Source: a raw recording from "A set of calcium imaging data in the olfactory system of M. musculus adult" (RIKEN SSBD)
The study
Two-photon calcium imaging in living adult mice at several levels of the olfactory system, comparing activity during nasal airflow (natural breathing, artificial sniffing or continuous flow) and during odors.

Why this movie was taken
It is one trial of a series on mechanosensory (airflow) responses, not chosen for what it shows. It films olfactory sensory neuron cell bodies in the olfactory epithelium with GCaMP (variant not recorded; brighter when calcium rises). The site and an odor of unknown identity are inferred from a folder name. Artificial sniffing is inferred at one cycle per 0.6 s. Stimulus times are not recorded; odor onset is put at about 49 s only by inference from other trials in the series. Both panels show the same 509 x 24 µm strip, 0.66 µm per pixel before 3x enlargement. Top: fluorescence in gray. Bottom: dF/F against the 42-47 s mean, blurred: black no change, red +18%, yellow +48%, white +90% or more, blue -15%, cyan -30%. The 282 frames, 0.106 s apart, each average 3 scans and cover 30.0 to 59.8 s of a 60 s recording. Motion and bleaching are not corrected; airflow may move the tissue.

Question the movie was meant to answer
Does calcium in individual sensory neuron cell bodies change during artificial sniffing or the probable odor period, and if so when and in which cells?

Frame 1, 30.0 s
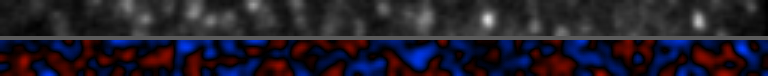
The olfactory sensory neurons here are at or near rest, with no cell body clearly in a calcium response. In the mouse olfactory epithelium, each of these bipolar neurons normally expresses one odorant receptor type, sends a dendrite tipped with cilia into the nasal mucus, and sends an axon to the olfactory bulb. Other work shows that receptor activation raises cAMP through Golf and adenylyl cyclase III, opening cyclic nucleotide-gated channels. The resulting depolarization, amplified by calcium-activated chloride current, triggers spikes and calcium entry at the soma, where GCaMP would report it. Some of these neurons also respond to airflow pressure, apparently through the same cascade, so sniffing alone might activate a subset before the probable odor arrives.

The strip holds many dim, roughly round somata and two much brighter compact ones. Those two may contain more GCaMP or have higher resting calcium; brightness alone does not show that they are firing. Relative to the later 42–47 s reference, the epithelium shows an irregular mosaic of small rises and falls that do not clearly follow individual somata, as expected from noise and slight tissue movement. That reference probably includes sniffing too, so a sustained airflow response could be partly hidden in it.

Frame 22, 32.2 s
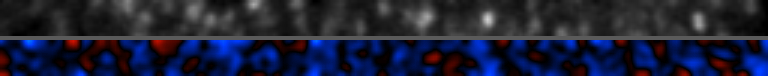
The sensory neurons remain near baseline, and no soma shows a calcium rise that builds and then decays over successive frames. The two brightest cells keep their place and stay bright with only small flicker, so their brightness still looks like a resting property, not a burst of firing.

What does vary is the strip as a whole, and it varies rhythmically. Signal in somata and in the tissue between them dips slightly below the reference at about 30.3, 31.1, 31.7 and 32.2 s and recovers between the dips, a swing of only 2–3% repeating about every 0.6 s. That matches the inferred sniff cycle. Neurons expressing different receptors would not be expected to lose calcium together that fast, and GCaMP in somata usually decays over several hundred milliseconds or longer. The epithelium is more probably shifting slightly through the focal plane with each sniff, although sniff times are not recorded and weak airflow responses in single cells could be hidden beneath the motion.

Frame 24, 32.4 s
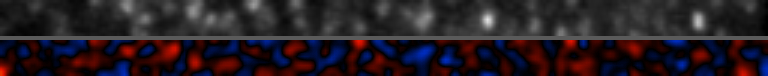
The sensory neurons are still at rest. The shared dip at 32.2 s is undone within about 0.2 s, first partly and then to a mix around or slightly above the reference. GCaMP can brighten this quickly when calcium enters, so speed alone does not rule out firing. However, the recovery spans dim somata and the tissue between them, and its small rises do not outline particular cell bodies. Airflow-sensitive neurons would more likely stand out as a scattered subset, each brightening and then fading more slowly.

The two brightest cells also return to about their usual level without overshooting it, which fits resting brightness rather than a burst of spikes. The soma cluster beside the central brightest cell does the opposite of the strip, falling a few percent as everything else recovers. A change in excitation would brighten all cells together, so the epithelium has more probably moved, bringing most cells back into focus and taking the cluster out of it. The recovery falls on the 0.6 s rhythm already running, which points to the sniff as the cause.

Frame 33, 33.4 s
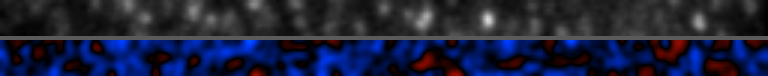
The sensory neurons still show no calcium response that builds and decays, and the whole epithelium keeps dimming on the same rhythm. Somata and the tissue between them fall below the reference at 32.8 s, return to a mixed baseline through 33.0–33.2 s, and fall again, more deeply, at 33.4 s. These continue the series of dips about 0.6 s apart that has run since the first second. Each sniff probably changes pressure in the nasal cavity and briefly shifts the epithelium through focus. The match is still only in period, since the sniff rate is itself inferred, and a rhythmic artifact remains possible.

In the soma cluster beside the central brightest cell, one part brightens at 33.4 s while most neighbors dim. The cluster also sat relatively higher in the dips at 31.1 and 32.2 s than in the highs between them, so it has probably moved into focus again. Calcium may also be starting to rise; a single frame cannot decide.

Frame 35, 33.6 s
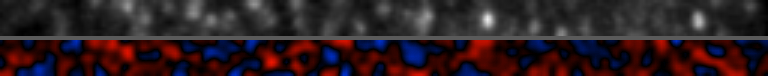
The sensory neurons still show no calcium response that builds and decays; the epithelium as a whole completes another dip and rebound. Somata and the tissue between them are still mostly below the reference at 33.5 s, though less deeply, then shift to a patchy state largely above it at 33.6 s. Recovery again takes about 0.2 s, as after the dips at 32.2 and 32.8 s, which supports a recurring displacement, probably driven by each sniff.

The cluster beside the central brightest cell argues against the possible calcium rise raised at 33.4 s. Its brighter part persists at 33.5 s, but much of the cluster falls below the reference at 33.6 s, just as most of the strip brightens. Somatic GCaMP would usually fade more slowly, so these cells were more likely carried into focus while their neighbors moved out, although noise could contribute. Small airflow responses could still be hidden beneath this motion.

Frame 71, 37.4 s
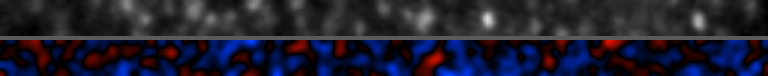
The sensory neurons still show no convincing calcium response, and the epithelium simply keeps cycling. Somata and the tissue between them rise above the reference and fall below it about six times between 33.6 and 37.4 s, once every 0.6 s or so, with highs near 33.6, 34.3, 34.9, 35.5, 36.2, 36.7 and 37.2 s. Averaged over whole cycles their fluorescence stays nearly level, within about 1%, so there is neither a slow loss of calcium nor bleaching strong enough to see. Such regular repetition across so many cells supports tissue rocking through focus with each sniff. The two brightest cells keep their places and stay bright.

The cluster beside the central brightest cell averages a few percent below the reference around 31–33 s and comes close to it by 34 s. A rise that small and slow could be a slight change of focus, and a weak change in resting calcium cannot be excluded. Part of the cluster again stands above the reference at 37.0 and 37.4 s, when most of its surroundings dim, which continues its opposite phase.

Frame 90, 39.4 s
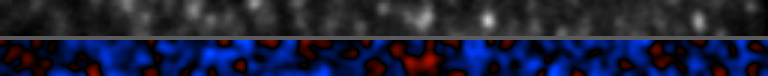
The sensory neurons still show no clear calcium response, and the epithelium's rhythmic brightening and dimming goes on unchanged. Somata and the tissue between them are mostly below the reference at 38.1 s, above it at 38.5 s, below at 38.8 s, above at 39.1 s and strongly below at 39.4 s. That spacing fits the inferred 0.6 s sniff cycle, with airflow probably rocking the tissue through focus.

The cluster beside the central brightest cell is the main exception. Part of it stays modestly above the reference from about 38.7 to 39.4 s, most obviously when its neighbors dim at 38.8 and 39.4 s but also through the high at 39.1 s, when its opposite phase should have lowered it. Movement into focus as the surroundings leave it explains the peaks, but this persistence between dips keeps a weak airflow-driven calcium rise possible.

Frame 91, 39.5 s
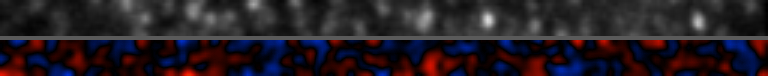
The sensory neurons still show no distinct calcium response; the epithelium is rebounding from the dip at 39.4 s. Within a single 0.1 s frame, somata and the tissue between them go from mostly below the reference to a patchy mix slightly above it, and the two brightest cells hold their places. Beside the central brightest cell, the strongly dimmed tissue returns close to baseline, with only small patches either side of it. A recovery shared by so many cells, which probably express different receptors, again suits tissue moving back into focus after a sniff better than simultaneous firing.

In the cluster beside that cell, the average excess falls from about 7% to about 3% as its neighbors recover, and the raised patch is smaller and slightly displaced. Falling while the rest rises again fits cells leaving focus as their neighbors enter it. The fall is not complete, so a weak, lingering calcium rise remains possible, but what is left is hardly larger than the cluster's usual flicker.

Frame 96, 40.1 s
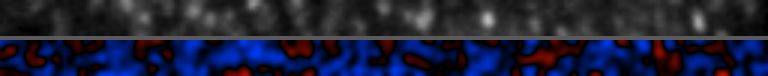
The sensory neurons still show no separable calcium response, and the epithelium goes through about one more sniff-length cycle. Somata and the tissue between them rise from a mixed state to mostly above the reference at 39.6–39.8 s, then slide through a mixed state at 39.9 s to mostly below it by 40.0–40.1 s. This new low comes about 0.6–0.7 s after the one at 39.4 s, again near the inferred sniff period. The central brightest cell also dims at 40.1 s, as expected if it is being carried partly out of focus.

The cluster beside that cell drops slightly below the reference at 39.6–39.7 s, while most of the strip is raised, and regains small raised patches as the strip dims. Its excess has therefore ended after about 0.8 s. A brief, weak calcium rise there cannot be excluded, but opposite-phase movement through focus again looks likelier than lingering calcium. Small airflow responses could still be masked.

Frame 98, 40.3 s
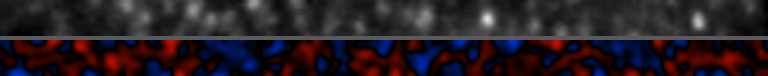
The sensory neurons still show no calcium response of their own; the epithelium rebounds from the 40.1 s low and is already slipping back. Somata and the tissue between them jump from mostly below the reference to mostly above it by 40.2 s, then settle to a mix only slightly above it at 40.3 s. The central brightest cell regains its usual brightness in that same step, which supports its dimming at 40.1 s as a brief departure from focus. Calcium could rise this fast, but a rise across so many neurons that begins fading within about 0.1 s fits tissue movement, probably sniff-driven, better than GCaMP decay.

The cluster beside that cell again goes against the trend: much of it sits below the reference at 40.2 s, and part remains there at 40.3 s. This repeat of its opposite phase further weakens the case for lingering calcium there, though a small airflow response could still be hidden.

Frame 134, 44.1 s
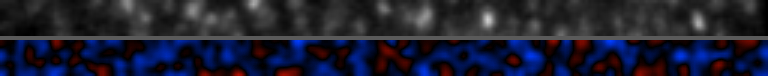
The sensory neurons still show no calcium response that builds and decays, and the epithelium runs through about six more sniff-length cycles. Between 40.3 and 44.1 s, somata and the tissue between them reach lows at about 40.6, 41.2, 41.9, 42.3, 42.9, 43.7 and 44.1 s, with highs between them that reach about 2% above the reference. Their average over whole cycles hardly changes, so calcium is not being lost slowly. The two brightest cells keep their places and look slightly dimmer at 44.1 s, as in other lows.

In the cluster beside the central brightest cell, a soma-sized spot rises at 42.7–43.0 s to a peak near 17% and is gone by 43.1 s. It spans the low around 42.9 s, so these cells probably came into focus as their neighbors left it, although its height is at the top of what the cluster shows and a brief calcium rise is possible. The cluster is also below the reference at 44.1 s, when its opposite phase should have raised it, so the pattern is not perfect in every frame.

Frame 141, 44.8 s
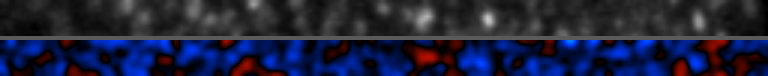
The sensory neurons still show no calcium response of their own; the epithelium completes one more sniff-length cycle between the lows at 44.1 and 44.8 s. Somata and the tissue between them stay mostly below the reference through 44.3 s, jump mostly above it by 44.4 s, then slide through a mixed state to mostly below again, the deepest low so far at about 3%.

The quick rise and slower fall resemble a calcium transient, but both involve nearly the whole strip. The cluster beside the central brightest cell also does the reverse: one soma-sized area is raised at 44.2 s, clearly dims at 44.4 s, and is raised again at 44.8 s. The cluster's 0.6 s ripple has in general run about half a cycle out of step with the rest, and its low at 44.1 s was a single-frame exception. These cells probably lie at a different depth, so the same displacement defocuses them, though small airflow responses could remain hidden.

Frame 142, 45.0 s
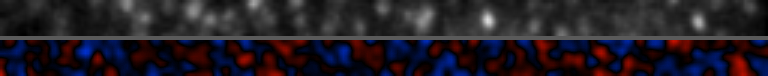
The sensory neurons still show no calcium response of their own; the epithelium is recovering from the low at 44.8 s. Within about 0.2 s, dim somata and the tissue between them go from mostly below the reference to a fairly even mix around it, and the central brightest cell brightens slightly. The high at 44.4 s came about 0.6 s earlier, so this rebound is on time for another sniff, although the even mix shows it is weaker or caught part-way.

In the cluster beside the central brightest cell, the soma-sized area raised at 44.8 s loses its excess and looks dimmer and more diffuse as its surroundings recover. That supports these cells leaving focus when their neighbors enter it, and such a quick loss would be fast for somatic GCaMP. The 42–47 s reference averages about eight sniff cycles, so it could hide a sustained calcium elevation but not remove a sniff-locked one; the tissue movement is what would mask that.

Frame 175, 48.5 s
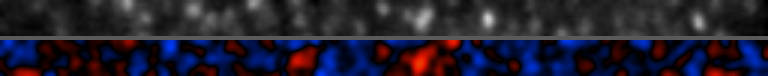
The cluster beside the central brightest cell now gives the strongest candidate so far for a calcium rise in individual sensory neurons. At 48.5 s the cluster averages about 15% above the reference, roughly twice its highest earlier value, and also looks brighter in the raw fluorescence. A second, soma-sized area on its side away from that cell is raised too, by up to about 17%. Most of the epithelium is below the reference, so a shared upward shift cannot explain this. The cluster rose in earlier lows through opposite-phase focus movement, but in the comparable low at 47.8 s it stayed near or below the reference, so its present rise is larger than that pattern predicts.

Early odor activation of a few neurons sharing sensitivity is possible, although the inferred onset is about 49 s and uncertain. One raised moment cannot exclude a larger focus shift; persistence through the next sniff would favor calcium entry. Elsewhere, somata and the tissue between them go on cycling about every 0.6 s, with lows near 46.5, 47.2, 47.8 and 48.4 s, which fits continued sniff-driven movement.

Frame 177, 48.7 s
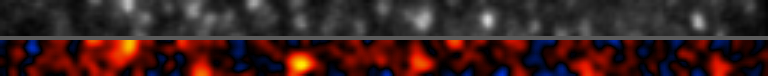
A scattered subset of sensory neurons now probably has rising calcium, on top of the epithelium's usual sniff rebound. The soma-sized area beyond the cluster climbs over successive frames from about +18% at 48.5 s to about +50% at 48.7 s, and a compact cell body there becomes clearer in raw fluorescence. A more distant soma at the strip's edge goes from barely raised to nearly as high, and several smaller sites begin to rise. The general rebound cannot explain such unequal gains, while the central brightest cell stays near baseline.

The cluster stays raised as its surroundings recover, instead of falling as in earlier rebounds. That strengthens the case for calcium entry there, although it is not climbing further. Scattered cells sharing sensitivity to one odor would give this pattern, and the inferred onset near 49 s is uncertain enough to allow it. Airflow activation or an unusually large focus shift remains possible until the rises outlast a sniff cycle.

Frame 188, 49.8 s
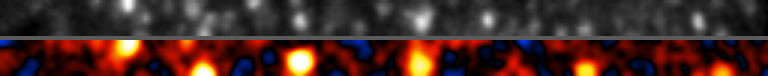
A scattered subset of sensory neurons is now in a clear, sustained calcium response, meeting the test of outlasting a sniff cycle. At least six sites stay raised while the surrounding epithelium dips at 49.1 s and recovers by 49.3 s. The soma beyond the cluster leads, reaching the display's +90% limit by 49.2 s; its raw fluorescence keeps climbing after that, so its real rise is already larger. Two cells at the strip's edges reach the limit by about 49.5 s. Two more at the bottom edge, on the far side of the central brightest cell, are already rising by about 49.0–49.3 s but stay lower, near +45–60%. The two brightest cells show no matching rise. The cluster's pause at 48.7 s was temporary: it climbs to near +90% by 49.6 s, easing when its surroundings brighten at 49.3 and 49.8 s, so opposite-phase focus motion probably still ripples its signal.

Odor probably opens cyclic nucleotide-gated channels in neurons with suitable receptors, and continued firing keeps somatic calcium high. Differing receptor sensitivities could explain the unequal rises. Unchanged sniffing alone would not readily explain this new onset, but without stimulus times a change in airflow remains possible.

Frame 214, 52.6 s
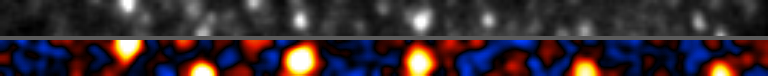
The responding sensory neurons climb to their calcium peak in this interval, about 2–3 s after the response began, and six main sites stay high through five inferred sniff cycles, including the surrounding dip at 52.6 s. Raw fluorescence still rises where the display limit hides it: averaged over sniffs, the soma beyond the cluster grows from about +120% at 49.8 s to about +195% at 51.6 s and then levels off. The two bottom-edge cells on the far side of the central brightest cell peak at about the same time, 51.5–51.7 s, and are easing slightly by 52.6 s. That cell and the other brightest one still show no matching rise, so response follows cell identity, not resting brightness.

Odor-gated channels probably keep being reopened as odor is drawn in, and slow somatic GCaMP decay may merge the sniffs into a plateau. In awake mice, other work does see responses of these neurons locked to single breaths (PMC9354957). Here the cluster still eases at 52.2 s and recovers at 52.6 s, opposite to its surroundings, so its ripple is better explained by focus motion than by pulses of calcium.

Several weaker sites, most of them at the top edge, also respond, by about +15–30%. One peaks near 51 s and falls by roughly a quarter by 52.6 s even when averaged over a sniff, so part of its decline is probably real.

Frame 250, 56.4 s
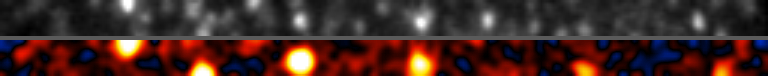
The responding sensory neurons are now all coming down from their peak, at unequal speeds. Averaged over sniffs, the bottom-edge soma nearest the central brightest cell falls fastest, from about +77% at 52.6 s to about +39%, and the other one beyond it from about +54% to about +40%. The cluster shrinks and falls back from the display limit. The three sites still at that limit are fading too: in raw fluorescence, the soma beyond the cluster drops from about +190% to about +150%, and the bottom-edge cell on the same side from about +127% to about +90%. The weaker sites fade most completely, and most have lost about half or more of their rise by 56.4 s. The surrounding epithelium only keeps its 0.6 s cycle and does not decline with them, so neither a shared shift nor bleaching explains the fading.

This decline over seconds probably reflects weakening calcium entry rather than GCaMP decay alone. Calcium feedback on the cAMP cascade adapts these neurons in other work, by lowering channel affinity, inhibiting adenylyl cyclase and speeding cAMP breakdown (PMC8046925). Falling odor concentration, which would release poorly matched receptors first, is equally possible, since odor offset is unrecorded.

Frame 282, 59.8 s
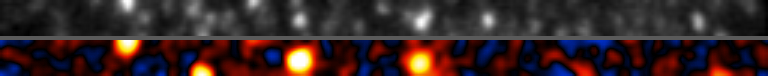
The sensory neuron response keeps fading unequally: weakly responding cells come close to baseline while the strongest sites keep much of their calcium until the movie ends, about 11 s after it began. Of the two bottom-edge responders beyond the central brightest cell, the nearer one declines to about +20%, roughly a quarter of its peak; its drop at 59.2 s is one frame, not a return to rest. The other holds about +30%, near half of its peak. Its jumps, such as the dip at 57.6 s and the high at 58.6 s while the epithelium is low, are probably focus motion, because like the cluster it has moved opposite to its surroundings since before the response.

The cluster declines only slowly, from about +79% at 56 s to about +66%, so its drop was the start of a gradual fall, not a quick return. The soma beyond it still reads at the display limit, yet its raw fluorescence has fallen to about two thirds of its peak rise, and the strong bottom-edge cell to little more than half. The best-responding neurons therefore fade too, only later and less. Long survival of these sites probably means continued channel opening, either because odor persists or because it clears slowly; no offset is recorded. The epithelium continues its sniff-length cycle.

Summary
Mouse olfactory sensory neurons detect odorants through receptors on their cilia. Other work shows that cAMP-gated channels then depolarize the cell, spikes travel to the olfactory bulb, and calcium enters the soma, where GCaMP reports it. Airflow can activate some of these neurons too. From 30.0 to about 48.3 s, no soma showed a convincing calcium response. Throughout the movie the whole epithelium dimmed and brightened every 0.60 s by about 2%, up to about 5% in single somata, probably because sniffing moved it through focus: the soma cluster rippled in opposite phase, which a change in excitation would not produce. At 48.4–48.7 s a scattered subset began to rise. Six main sites and several weaker ones responded, most reaching half of their own peak by 49.0–49.7 s and peaking at about 51–52 s. The soma beyond the cluster rose to about +195%, twice what the display can show. All then faded. By the end the weakest sites and one bottom-edge cell kept about a sixth to a third of their peak rise, while the four strongest, the cluster, the soma beyond it and one cell at each edge, kept roughly 55–80%. Odor probably drove this response, with receptor match setting which neurons joined and how strongly.

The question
Partly answered. Calcium clearly rises in a few individual somata around the probable odor period: absent through 48.3 s, emerging at 48.4–48.7 s, sustained at 49.3–52.6 s and still strong in four sites at 59.8 s. The same six sites respond at the same times in three companion trials, so the pattern belongs to the stimulus and these cells, not to chance. The two brightest cells show no matching rise. The link to odor is inferred, because neither stimulus times nor odor identity are recorded and an airflow change is possible.

For sniffing, the movie shows no separable response in any soma, but it cannot exclude one. The 0.6 s ripple is shared by somata and the tissue between them. Across the four trials the cluster's ripple shifts from clearly opposite to slightly in step with the rest, as expected if it depends on focus rather than on the cell. Small airflow responses could be masked, and a sustained one would be hidden in the 42–47 s reference, since the rhythm runs throughout. Imaging of axon terminals in the bulb found airflow responses in about half of glomeruli (cited in PMC13116878), so a silent strip would not be the obvious expectation.

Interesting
1. Most of the weakest responders reached half of their own peak as early as the strong ones or earlier, at about 48.5–49.2 s, yet faded first, falling below three quarters of peak by about 52–52.5 s while the strongest did so at 55 s or later. Poorly matched receptors may drop out first as odor falls or the cascade adapts. Diverse response time courses among these neurons are known (PMC7335155). Sure of the order, unsure of the cause. Test: a concentration series with recorded odor timing; survival should follow each cell's threshold.

2. The four strongest sites stayed raised for about 11 s but not flat. The soma beyond the cluster lost about a third of its peak rise and the strong bottom-edge cell almost half, mostly hidden by the display limit; the cluster and the top-edge cell lost at least a quarter and a fifth. Adaptation, slow odor clearance or both would do this. Moderately sure of the sizes, which are read from raw fluorescence. Test: measure raw traces past a known odor offset, with and without sniffing.

3. The two brightest resting cells never joined. They may express unmatched receptors with more GCaMP, or have high resting calcium that leaves GCaMP little range, or be unhealthy. Sure they did not visibly respond, unsure why. Test: try an odor panel, add forskolin to raise cAMP, and compare against a calcium-independent red reference.

